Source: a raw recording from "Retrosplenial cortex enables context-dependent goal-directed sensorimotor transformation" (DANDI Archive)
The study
Thirsty head-fixed mice lick for water within 1 s of a 3 ms single-whisker deflection, rewarded in only one of two background noises, which alternate every 20 trials. Licking after a 10 ms tone is always rewarded. The authors ask how context changes cortical activity between sensation and movement.

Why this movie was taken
It is one of many recordings in the collection, not chosen for what it shows. Awake mouse RD054, left dorsal cortex, widefield through the cleared skull; GCaMP6f in layer 2/3 excitatory neurons (line inferred), brighter with more population calcium. One panel, dF/F minus each pixel's 25th percentile, -1.7% (black) to +5.4% (white). Anterior right, lateral up, midline at the bottom; top right corner outside the brain. Raw pixels 27.8 µm, enlarged 2x. 200 frames, 0.15 s each (15 raw frames averaged), 0-29.85 s. Pink noise (whisker not rewarded): 2.9 s whisker, first lick ~3.2 s, no water; 12.8 and 28.4 s no-stimulus trials, no lick response; 21.6 s tone, first lick ~21.9 s, water. Other movements are unlisted. Single cells are not resolved; blood volume and uncorrected motion or bleaching can alter brightness.

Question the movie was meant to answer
Does cortical fluorescence change around whisker, tone and no-stimulus trials, and if so where and when?

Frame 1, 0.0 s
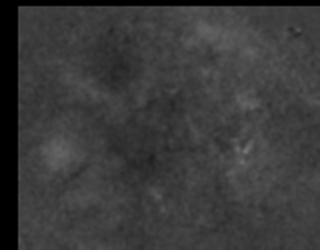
The excitatory neurons of layer 2/3 across the left dorsal cortex are close to their quiet baseline, about three seconds before the first whisker deflection. GCaMP6f reports the pooled calcium that enters these cells when they fire, so each patch sums spiking and local neuropil from many neurons. The sheet spans visual areas at the back, whisker and other body-map somatosensory areas more laterally, and motor and premotor areas in front. In other work, a brief deflection of a contralateral whisker first excites barrel cortex, then secondary somatosensory and whisker motor cortex within tens of milliseconds; licking adds broad frontal and orofacial activity. At 0.15 s per frame, much of that sequence will merge.

The trials ask whether a whisker touch that earns no water in this noise, a rewarded tone and an absent stimulus recruit these areas differently. Because the mouse licks after both stimuli here, sensory and movement signals will be hard to separate.

For now, most of the cortex sits near each pixel's low reference level. Weak activity persists in a posterior patch, probably visual cortex, and in a diffuse anterolateral band, while central and posterolateral cortex is slightly lower. This unevenness probably reflects ongoing spontaneous activity. The sharp streaks in frontal cortex look vascular, so small motion or blood-volume changes could produce them.

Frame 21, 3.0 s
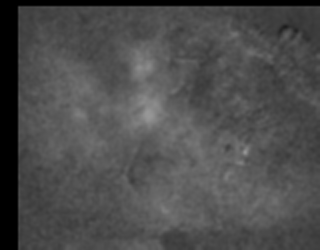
The left cortex now shows a coordinated rise in layer 2/3 calcium, about 0.1 s after the whisker touch and just before the first registered lick. It is strongest in two foci in lateral parietal cortex, which begin faintly in the frame that contains the touch and now stand about 0.7% above their surroundings. The more medial is probably barrel cortex and the more lateral secondary somatosensory cortex: both lie about half a millimetre in front of approximate atlas positions. In another recording of this mouse, a touch with no lick response lit a closely matching pair. Weaker signal rises in posterior cortex, which was low half a second earlier, and in medial frontal cortex, where whisker and premotor areas lie.

Before the touch, fainter patches waxed and waned in central, posterior and lateral cortex, so the earlier unevenness does look spontaneous. One lay close to the medial focus at 2.5 s, so ongoing activity may contribute. The timing and the paired foci favour a sensory response, while the broad component could also reflect whisking, arousal or lick preparation. Slight vessel edges suggest the brain begins to move, but this would not readily produce the smooth foci.

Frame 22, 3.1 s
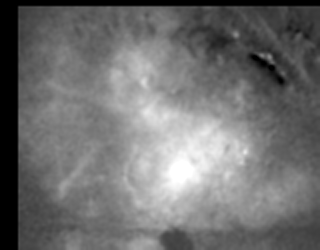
Within one frame, layer 2/3 activity has spread from the early lateral parietal foci into a much stronger response across central and medial sensorimotor cortex. The peak lies well medial and anterior to the presumed barrel focus and saturates the display. Its position suggests limb or trunk sensorimotor cortex, though this is a guess. A bright band runs forward through tongue-jaw sensory and motor cortex, which gain about 2% in this step, as expected when a mouse starts to lick. The two parietal foci brighten in place, and a third lateral parietal spot begins just behind them.

This second phase falls about 0.2 s after touch, around the first lick, so it probably reflects movement and its sensory feedback more than the touch itself. The parietal part may still be sensory, because after a touch without licking in this mouse those foci also peaked at this delay. Limb and posture movements are not recorded here.

Visual and midline cortex also gain 1 to 1.5%, vessels stand out brightly and edges appear at the anterolateral margin. In a calcium-insensitive GFP mouse doing this task, vessels and the midline brightened similarly during movement, so the broadest component may not be firing. The smooth medial peak, above 5%, is too strong and local for that.

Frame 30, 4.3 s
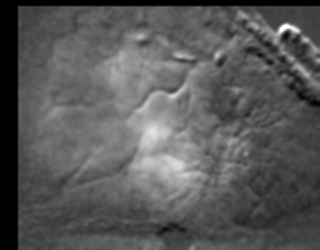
Layer 2/3 activity peaks at about 3.3 s, just after the first lick, and then recedes unevenly. Medial frontal cortex loses more than half its signal by 3.6 s, from about 3.0 to 1.2%. Medial sensorimotor cortex, saturated at the peak, stays above 4% until 4.1 s and still reads about 3.6% at 4.3 s, split into two patches. The touch-evoked barrel spot fades after 3.5 s, while a separate lateral parietal focus, about 0.4 mm behind the presumed secondary somatosensory spot, appears at 3.3 s and stays prominent until about 4.2 s.

GCaMP6f usually decays within a few hundred milliseconds, so this remainder probably reflects continued firing, perhaps driven by unrewarded licking, posture changes and their sensory feedback. The new parietal site also suggests facial or body feedback rather than a lasting response to the touch.

The brain had begun to shift with the broad rise at 3.1 s. At 3.6 s the anterolateral edge reverses contrast, and vessel relief then strengthens to 4.2 s. This supports body movement, makes fine patch borders unreliable and may account for part of the sudden frontal drop, so that drop is weak evidence for a brief motor command.

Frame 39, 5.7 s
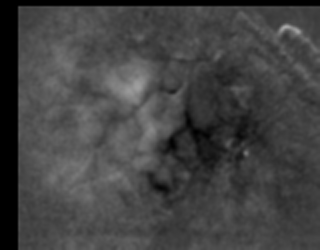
Layer 2/3 neurons in medial sensorimotor cortex fire again rather than simply winding down. Their two remaining patches brighten sharply at 4.5 s, when the more lateral one saturates; it fades by 4.8 s as the more medial one peaks. This shift from patch to patch, over a second after the first lick, suggests another bout of limb or trunk movement with its sensory feedback. Vessel relief falls to about a third of its maximum between 4.8 and 5.1 s, so the brain has moved most of the way back, though a remnant persists at 5.7 s.

A smaller wave follows at 5.4 s, when medial, central, lateral parietal and posterior cortex brighten together. The medial part drops within 0.3 s, leaving a lateral parietal patch that stands out through 5.7 s, perhaps from whisking or spontaneous firing.

Meanwhile, branching vessels darken from about 5.0 s through the formerly active central cortex and toward frontal cortex, most strongly by 5.7 s. This probably reflects functional hyperaemia: active neurons trigger vessel dilation, and the added haemoglobin absorbs light. Low signal here therefore need not mean neuronal silence.

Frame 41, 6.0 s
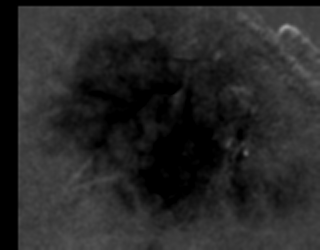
Layer 2/3 firing in the lateral parietal cortex has probably stopped, exposing the blood-volume response left by the earlier activity. The parietal patch fades almost completely by 5.8 s, and by 6.0 s its territory lies well below its reference level. The central and medial sensorimotor area, already darkening along its vessels, now reaches the display floor as the dark zone fills in the tissue between branches.

Both dark zones roughly match the areas that responded after the touch and lick, while the posterior and medial margins stay near reference. That match, the vessel-led spread and the delay of nearly 3 s fit functional hyperaemia. The last 0.3 s is fast for blood volume alone, so falling calcium as a burst ended probably adds to it. A real pause in firing below baseline is also possible, but this uncorrected signal cannot separate it from absorption. Vessel relief has not returned, so brain displacement is a poor explanation.

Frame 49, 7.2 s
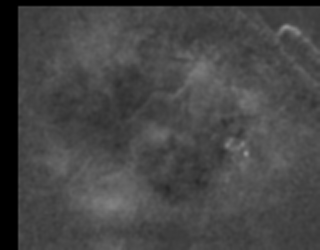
The blood-volume dimming has probably passed its peak, and layer 2/3 firing is building again with no listed stimulus. The dark zones deepen and merge at 6.2 s, about 3 s after the lick-related peak, then shrink to two islands by 6.8 s. Frontal and tongue-jaw cortex and the central strip between the islands clear first. The medial sensorimotor island, where the signal had been strongest and longest, stays very low until about 6.8 s; the posterior parietal island, last active at 5.4-5.7 s, is the larger remnant at 7.0 s. Slow recovery where activity was strongest or latest fits a vascular response.

Much of the central recovery takes only about 0.3 s after 6.6 s, probably too fast for vessels relaxing alone, so renewed calcium entry likely adds to it. Separate patches support this: anterolateral cortex near the tongue-jaw areas brightens by 7.0 s, and a posteromedial area, perhaps visual or retrosplenial, rises within one frame at 7.2 s. Their scatter and modest size suggest spontaneous activity rather than a new movement, although whisking or a posture shift cannot be excluded.

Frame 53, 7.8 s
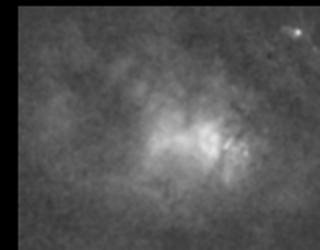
Layer 2/3 neurons in central sensorimotor cortex fire together again, although no stimulus is listed. Up to 7.5 s activity stays patchy and the posteromedial patch is fading. By 7.7 s a broad central patch rises, and by 7.8 s it is brighter still, with a new peak at its anterior end. Going from dim to bright within 0.3 s points to calcium entry rather than vessels relaxing.

The burst overlaps the lateral part of the territory that responded around the first lick, but strong signal covers only about a fifth of that earlier area and the medial peak region reaches only about 2%, against more than 5% then. Part of the lick-related pattern can therefore be recruited without a whisker touch, which mildly supports the guess that the second phase at 3.1 s reflected movement.

Edges near the anterolateral brain margin change abruptly at 7.7 s, as the remaining displacement relaxes, suggesting a small movement as the rise begins. The mouse probably shifts its limbs or posture, though unlisted licking or whisking remains possible. Lateral parietal cortex returns to near reference but shows no strong focus, which argues against a strong whisker input.

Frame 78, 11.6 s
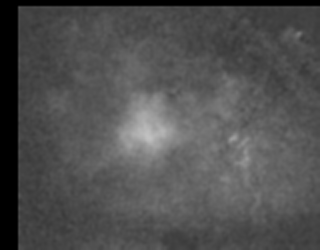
Layer 2/3 activity shifts from the broad sensorimotor burst to a more posterior area, probably at the limb or trunk somatosensory and parietal border, which then fires in repeated short bursts. By 8.4 s the anterior peak has gone, leaving a modest central patch. At 9.0 s a compact focus brightens to about 3%, with weaker patches trailing toward lateral parietal cortex, and dims by 9.5 s. A stronger burst at 9.8 s spreads as a band into lateral parietal cortex and forward into tongue-jaw sensory cortex. Further peaks of about 3% follow at 10.7 s and 11.3-11.6 s, with diffuse activity between them.

With no stimulus listed, this recurring focus probably reflects small posture or limb adjustments and their feedback, or rhythmic spontaneous firing. Frontal motor cortex rises only slowly, by about 1%, which argues against strong movement-related recruitment like that around the first lick. The bright anterolateral edge fades by 9.0 s, so the earlier displacement probably relaxes.

No deep vascular dimming follows the 7.8 s burst. That burst was smaller and shorter and may have driven less dilation, or continuing calcium signals may mask it. The cortex is therefore not at rest shortly before the 12.8 s no-stimulus trial.

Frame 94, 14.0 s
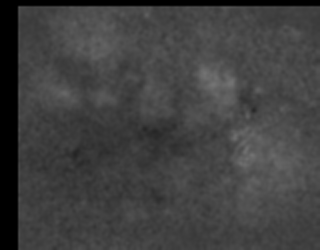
Layer 2/3 neurons keep producing brief, shifting bursts through the no-stimulus trial at 12.8 s, with no sign of the strong sequence that followed the whisker touch and first lick. The central focus fades by 12.0 s, leaving a faint oblique band toward posteromedial cortex. At 12.9 s, in the first frame after trial onset, central, tongue-jaw sensory and medial frontal cortex brighten together. The rise moves into medial sensorimotor cortex by 13.1-13.2 s at about 2.4%, beside a compact posterior focus. By 13.5 s the broad patch has nearly gone while the focus lingers.

With no stimulus and no lick response, this rise is probably spontaneous or tied to a small posture or whisker movement. Faint vessel relief in anterolateral cortex at 12.8 s, in the onset frame, supports slight movement, so the close timing to the trial may be chance. Lateral parietal cortex brightens only diffusely, without the touch-evoked pair of foci, as expected without a touch.

By 14.0 s weak patches remain in posterolateral, anterolateral and frontal cortex. Central cortex is slightly low, perhaps from falling calcium plus mild blood-volume dimming.

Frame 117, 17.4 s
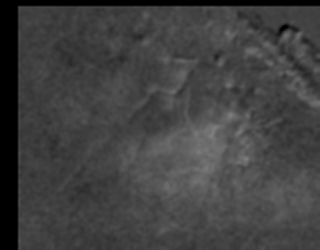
Layer 2/3 neurons in central and medial sensorimotor cortex are active together again at 17.4 s, probably as the mouse moves. No stimulus is listed, yet sharp vessel relief and a strong edge at the anterolateral brain margin show that the brain has shifted. The broad rise is smooth, so displacement alone is a poor explanation, though its borders are unreliable.

Before that, two small spontaneous-looking bursts ran their course. At 14.6 s a compact medial focus fired with a lateral parietal band and faded by 15.0 s; at 15.2 s the medial focus fired again with a second, more posterior central patch, and by 15.6 s both were faint.

Central and lateral parietal cortex then drops below reference twice. The first dip deepens from 15.9 s to about -1.2% at 16.2 s and mostly lifts by 16.5-16.8 s; the second returns in much of the same territory at 17.0-17.3 s. Both spare the medial focus. Two dips within 1.5 s, each ending quickly, fit hyperaemia alone less well than at 6.0 s, so synchronous pauses in firing probably contribute. Posterior areas fire during the dips: posteromedial cortex briefly at 16.2 s, and a compact area, probably visual cortex, more strongly at 17.1 s.

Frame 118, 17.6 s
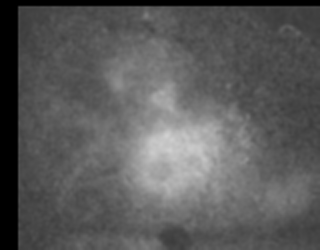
Layer 2/3 neurons in central and medial sensorimotor cortex now fire much more strongly together, turning the faint rise at 17.4 s into a broad, bright response within one frame. The vessel relief and the edge at the anterolateral brain margin have almost vanished, so the brain is back near its usual position just as the signal grows. This makes displacement an unlikely source, and the speed argues against blood volume. Brain shift first and stronger activity next fits a brief limb or trunk movement followed by sensory feedback, although averaging and indicator lag blur the order of onset.

Lateral parietal cortex joins in, with two small foci within a diffuse rise, and a weaker patch appears in medial frontal cortex. With no whisker deflection listed, self-generated whisking or body contact probably contributes. These foci do not match the sites of the touch-evoked pair, so their position, not just their presence, matters for reading a delivered touch. Tongue-jaw cortex gains only about 1%, less than around the first lick, which gives no support to strong licking.

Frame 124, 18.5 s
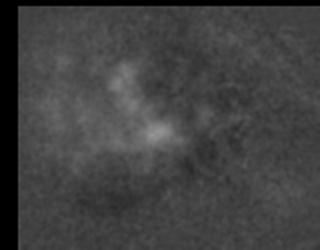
Layer 2/3 neurons complete a strong sensorimotor burst with no listed stimulus, then fall back within about half a second. Central and medial cortex saturates the display at 17.9 s, while the medial frontal patch brightens with it and the lateral parietal activity sharpens into two clear foci. The central and medial part closely resembles the response around the first lick, so that phase can arise without a delivered touch, probably from limb movement, self-generated whisking or an unlisted lick. The parietal foci, however, lie about 0.3-0.4 mm from the pair that followed the touch; the more lateral one matches the later focus of the lick phase.

The decline is uneven. Medial sensorimotor cortex and the frontal patch fade by 18.3 s, whereas a focus at the posterolateral side of the central response lingers, joined at 18.5 s to lateral parietal cortex by an oblique band. As GCaMP6f in both regions should decay similarly, this focus probably keeps firing, perhaps on touch or body feedback after the motor drive ends.

Central cortex in front of the focus and posteromedial cortex are now slightly low. Falling calcium probably dominates, with early hyperaemia possibly beginning.

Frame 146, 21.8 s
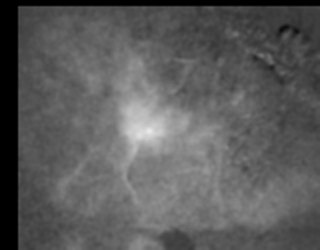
Layer 2/3 neurons in central sensorimotor cortex were already firing before the tone, and the response now broadens into medial and frontal cortex. The central focus jumps from near reference to about 3% at 21.5 s, together with a posterior parietal spot, in a frame that precedes the 21.6 s tone. It reaches about 4% at 21.8 s, just before the registered first lick. The tone therefore did not start it; spontaneous firing or an unlisted movement is more likely, and the mouse may have been moving when the tone came. The new broad rise at 21.8 s may reflect the tone, lick preparation or body movement, but bright vessel lines and anterolateral edges show brain displacement, so part of it may not be calcium.

Earlier, a second brief brain shift at 18.6-18.8 s accompanied renewed firing along the parietal-to-central band, which was gone by 19.5 s. Central cortex then dimmed to about -1.4% at 20.4-20.6 s, some 2.6 s after the 17.9 s peak, consistent with hyperaemia plus reduced firing. A sharply bounded posterior area, probably visual cortex, flashed at 20.0 s and more strongly at 20.7 s without a listed stimulus, returning near reference by 21.1 s. Its confinement suggests spontaneous or unlisted visual drive.

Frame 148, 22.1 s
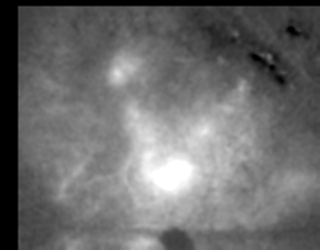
Layer 2/3 neurons in medial sensorimotor cortex take over during the tone trial, probably as the mouse licks and moves its limbs or trunk. At 21.9 s the central focus that began before the tone persists, a second focus appears anterior to it near tongue-jaw cortex, and the medial area brightens. By 22.1 s that medial area saturates, the central focus has faded into a weaker band, and modest activity reaches through tongue-jaw motor cortex. A fixed-strength movement artefact would not shift between areas like this, although the anterolateral edges show that the brain remains displaced.

A lateral parietal focus emerges at 21.9 s and sharpens by 22.1 s at the site that was active during the first lick and the 17.9 s burst, not at the main touch-evoked sites. It follows the central activity, whereas after the whisker touch the parietal pair came first. Place and order together support a sensory start in the touch trial, and self-generated whisking, facial contact or body feedback here. Reward cannot be separated from licking: water arrives at about this time, and the medial area also saturated during the unrewarded lick.

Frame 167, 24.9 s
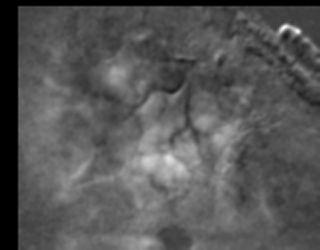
Layer 2/3 neurons in central and medial sensorimotor cortex stay active after the tone-trial lick and rise into a second peak, probably with renewed limb or trunk movement. The first response declines to about 3-3.5% by 22.7 s, and a small anterolateral patch stands out beside tongue-jaw motor cortex, perhaps engaged by licking. Medial frontal and midline retrosplenial cortex instead climb to about 3.5-3.8% at 22.8 s. That late rise outlines bright vessels and the midline while the brain is displaced, as happens in a calcium-insensitive GFP mouse during movement, so much of it is probably not firing.

Central and medial foci saturate again by 23.4-23.6 s. Medial patches persist at 24.4 s, when a lateral parietal focus also sharpens, probably from whisking, facial contact or body feedback. A similar resurgence followed the unrewarded lick, so water is not required, although drinking may prolong this one.

The anterolateral edge reverses contrast at 23.1 s, just before this peak, and vessel relief is strongest near 24.1 s, making fine patch borders unreliable.

By 24.9 s firing is waning and central vessels stand out as dark branches without bright partners. This comes nearly 3 s after the first medial peak, close to the earlier delay, and suggests functional hyperaemia is beginning again.

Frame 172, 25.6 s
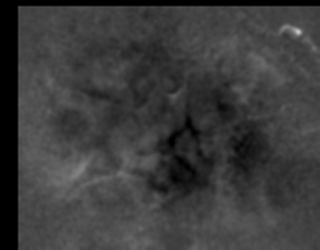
Layer 2/3 firing in medial sensorimotor cortex winds down, and blood-volume absorption probably takes over the signal. The active area shrinks toward its posterior side: the anterior part fades first, a compact focus holds through 25.2 s, and it is almost gone by 25.5 s. The lateral parietal focus persists until 25.4 s, then vanishes within about 0.3 s, so the bout probably ends with continued facial or body feedback, as it did after the first lick.

Meanwhile the vessel branches through central cortex darken and thicken, and by 25.6 s the tissue between them is dark too. The anterolateral relief was nearly gone by 25.2 s, so displacement does not explain these branches, which supports the earlier reading of hyperaemia. The delay, about 2-3.5 s after the two bouts, resembles that before 6.0 s, although the abrupt final drop probably includes falling calcium.

A separate frontal patch, between tongue-jaw motor and anterolateral motor cortex, darkens from 25.1 s. In a calcium-insensitive GFP mouse, orofacial motor cortex also dimmed along vessels about 2 s after rewarded licking began, so this patch probably marks blood drawn there by licking. Lateral parietal cortex dims less than at 6.0 s.

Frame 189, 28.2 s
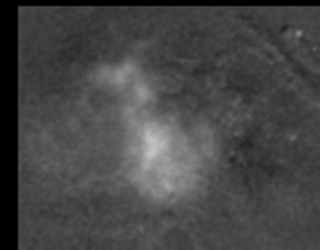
Layer 2/3 neurons probably pause together on top of the blood-volume dimming, then fire strongly again before the 28.4 s no-stimulus trial. By 26.1 s the dark vessel branches merge into a central dark zone; by 26.6 s darkness at the display floor spans central, posterior and lateral parietal cortex. Most of it lifts within about 0.4 s, too fast for vessels alone, as at 16.2 s. A small medial sensorimotor spot stays low past 27.2 s and a frontal patch near tongue-jaw motor cortex is still low at 28.2 s, a slower course that fits hyperaemia. Lateral parietal cortex therefore dims late rather than weakly, correcting the 25.6 s impression.

Posterior and posteromedial margins brighten first, at 26.7-26.9 s, followed at 27.0-27.3 s by anterolateral cortex at tongue-jaw sensory cortex, a compact central focus and a small lateral parietal spot; renewed spontaneous firing is likely. By 28.2 s central and medial sensorimotor cortex brightens, with a band to lateral parietal cortex, while the anterolateral edge reverses contrast. Movement with body and whisker feedback is probable, and because the burst precedes the trial, the trial cannot have caused it.

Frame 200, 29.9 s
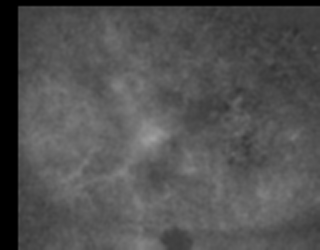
Layer 2/3 neurons run through two sensorimotor bursts around the no-stimulus trial, neither clearly tied to it. The first is already fading at 28.5 s, medial cortex before the central focus and lateral parietal cortex, and by 28.8 s only weak medial, central and diffuse posterior activity remains, the last perhaps visual.

The central focus is faint at 29.1 s, strengthens at 29.3 s, about 0.9 s after trial onset, with a band to lateral parietal cortex, and just saturates at 29.6 s. Paired parietal foci and a weaker medial patch accompany it. The anterolateral edge sharpens at 29.3 s and largely clears by the peak, so brain shift again precedes the strongest signal, as at 17.4-17.6 s. Limb or posture movement with whisker or body feedback is therefore probable.

By 29.9 s the focus has mostly faded, leaving weak posterior and medial frontal activity. Similar sensorimotor patterns thus recur without stimuli, and their parietal foci keep returning to nearly the same two sites. The pair that led in the touch trial lay elsewhere, about 0.3-0.5 mm away, so place as well as timing supports a sensory response there, though from a single trial.

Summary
Layer 2/3 excitatory neurons admit calcium when they fire, so GCaMP6f reports pooled local activity across sensory and motor cortex. Blood haemoglobin later absorbs some of that light. From a patchy baseline, two lateral parietal foci, probably barrel and secondary somatosensory cortex, brightened at 3.0 s after the whisker touch. Central, medial and tongue-jaw sensorimotor cortex followed at 3.1 s and peaked at 3.3 s, around the first lick, and medial cortex rose again at 4.5 s. Vessel-led dimming then covered the active areas, deepest at 6.0-6.2 s, probably functional hyperaemia plus falling calcium. Sensorimotor bursts also arose without a listed stimulus, weakly at 7.8 s and 9.0-11.6 s and strongly at 17.9 s, probably with movement. A central burst began at 21.5 s, just before the tone; medial cortex and a parietal focus joined at 21.9-22.1 s, and a second peak ran from 23.4 to 24.4 s. Dimming returned by 25.6 s and was widest near 26.6 s. Further bursts came at 28.2 and 29.6 s.

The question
Partly. Fluorescence clearly rises around both stimulus trials. After the touch, lateral parietal cortex leads (3.0 s), then central and medial sensorimotor cortex dominates (3.1-3.3 s). Around the tone, central cortex is already active beforehand (21.5 s), so only the broad, medial and parietal rise (21.8-22.1 s) could be tied to tone or lick. The 12.8 s no-stimulus trial has a moderate rise from 12.9 to 13.2 s with slight brain movement; around the 28.4 s one, a burst precedes onset (28.2 s) and another follows late (29.3-29.6 s), so no clear trial-locked response can be claimed. The parietal lead suggests a sensory response: its two foci match those after a touch without licking in this mouse, and the parietal foci of unstimulated bursts (17.9, 28.2, 29.6 s) lie elsewhere. Licking, movement, blood volume and single trials prevent separating sensation, action and reward. A calcium-insensitive GFP mouse in this task also shows midline and vessel brightening of up to about 2-3% with movement, so the broadest rises are not safely neuronal. Context cannot be tested in one noise.

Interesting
1. Deep dimming follows both lick-related responses by about 2.5-4.5 s, starting along vessels (5.7, 25.6 s), whereas the strong but shorter 17.9 s burst is followed by shallower dimming (20.4-20.6 s) and the small 7.8 s burst by none. Vascular responses may scale with the strength and duration of activity. A blood-volume contribution is likely, since a GFP mouse also dims along vessels after licking, and apparent GFP changes with behaviour are known from other work (PMC12119086); the scaling is tentative. Calcium-independent illumination (about 405 nm) or green reflectance in the same mouse would test it.

2. Central and lateral parietal cortex dips below reference twice, at 15.9-16.4 s and 17.0-17.3 s, recovering quickly between and sparing the medial focus active at 14.6 s, while posterior areas flash. These may be synchronous pauses in firing, perhaps linked to arousal. Confidence is low to moderate. Haemodynamic correction with simultaneous electrode recording and pupil tracking would test it.

3. Lateral parietal cortex uses different sites at different times: the touch lights one pair (3.0 s), while lick and movement bursts mostly light another, about 0.3-0.5 mm away (3.3, 17.9, 22.1, 24.6, 28.2, 29.6 s). The second set may receive feedback from other whiskers, face or limbs. Confidence is moderate for the separation and low for the cause. Mapping single-whisker and body touch in this mouse, with whisker and body video across many trials, would test it.

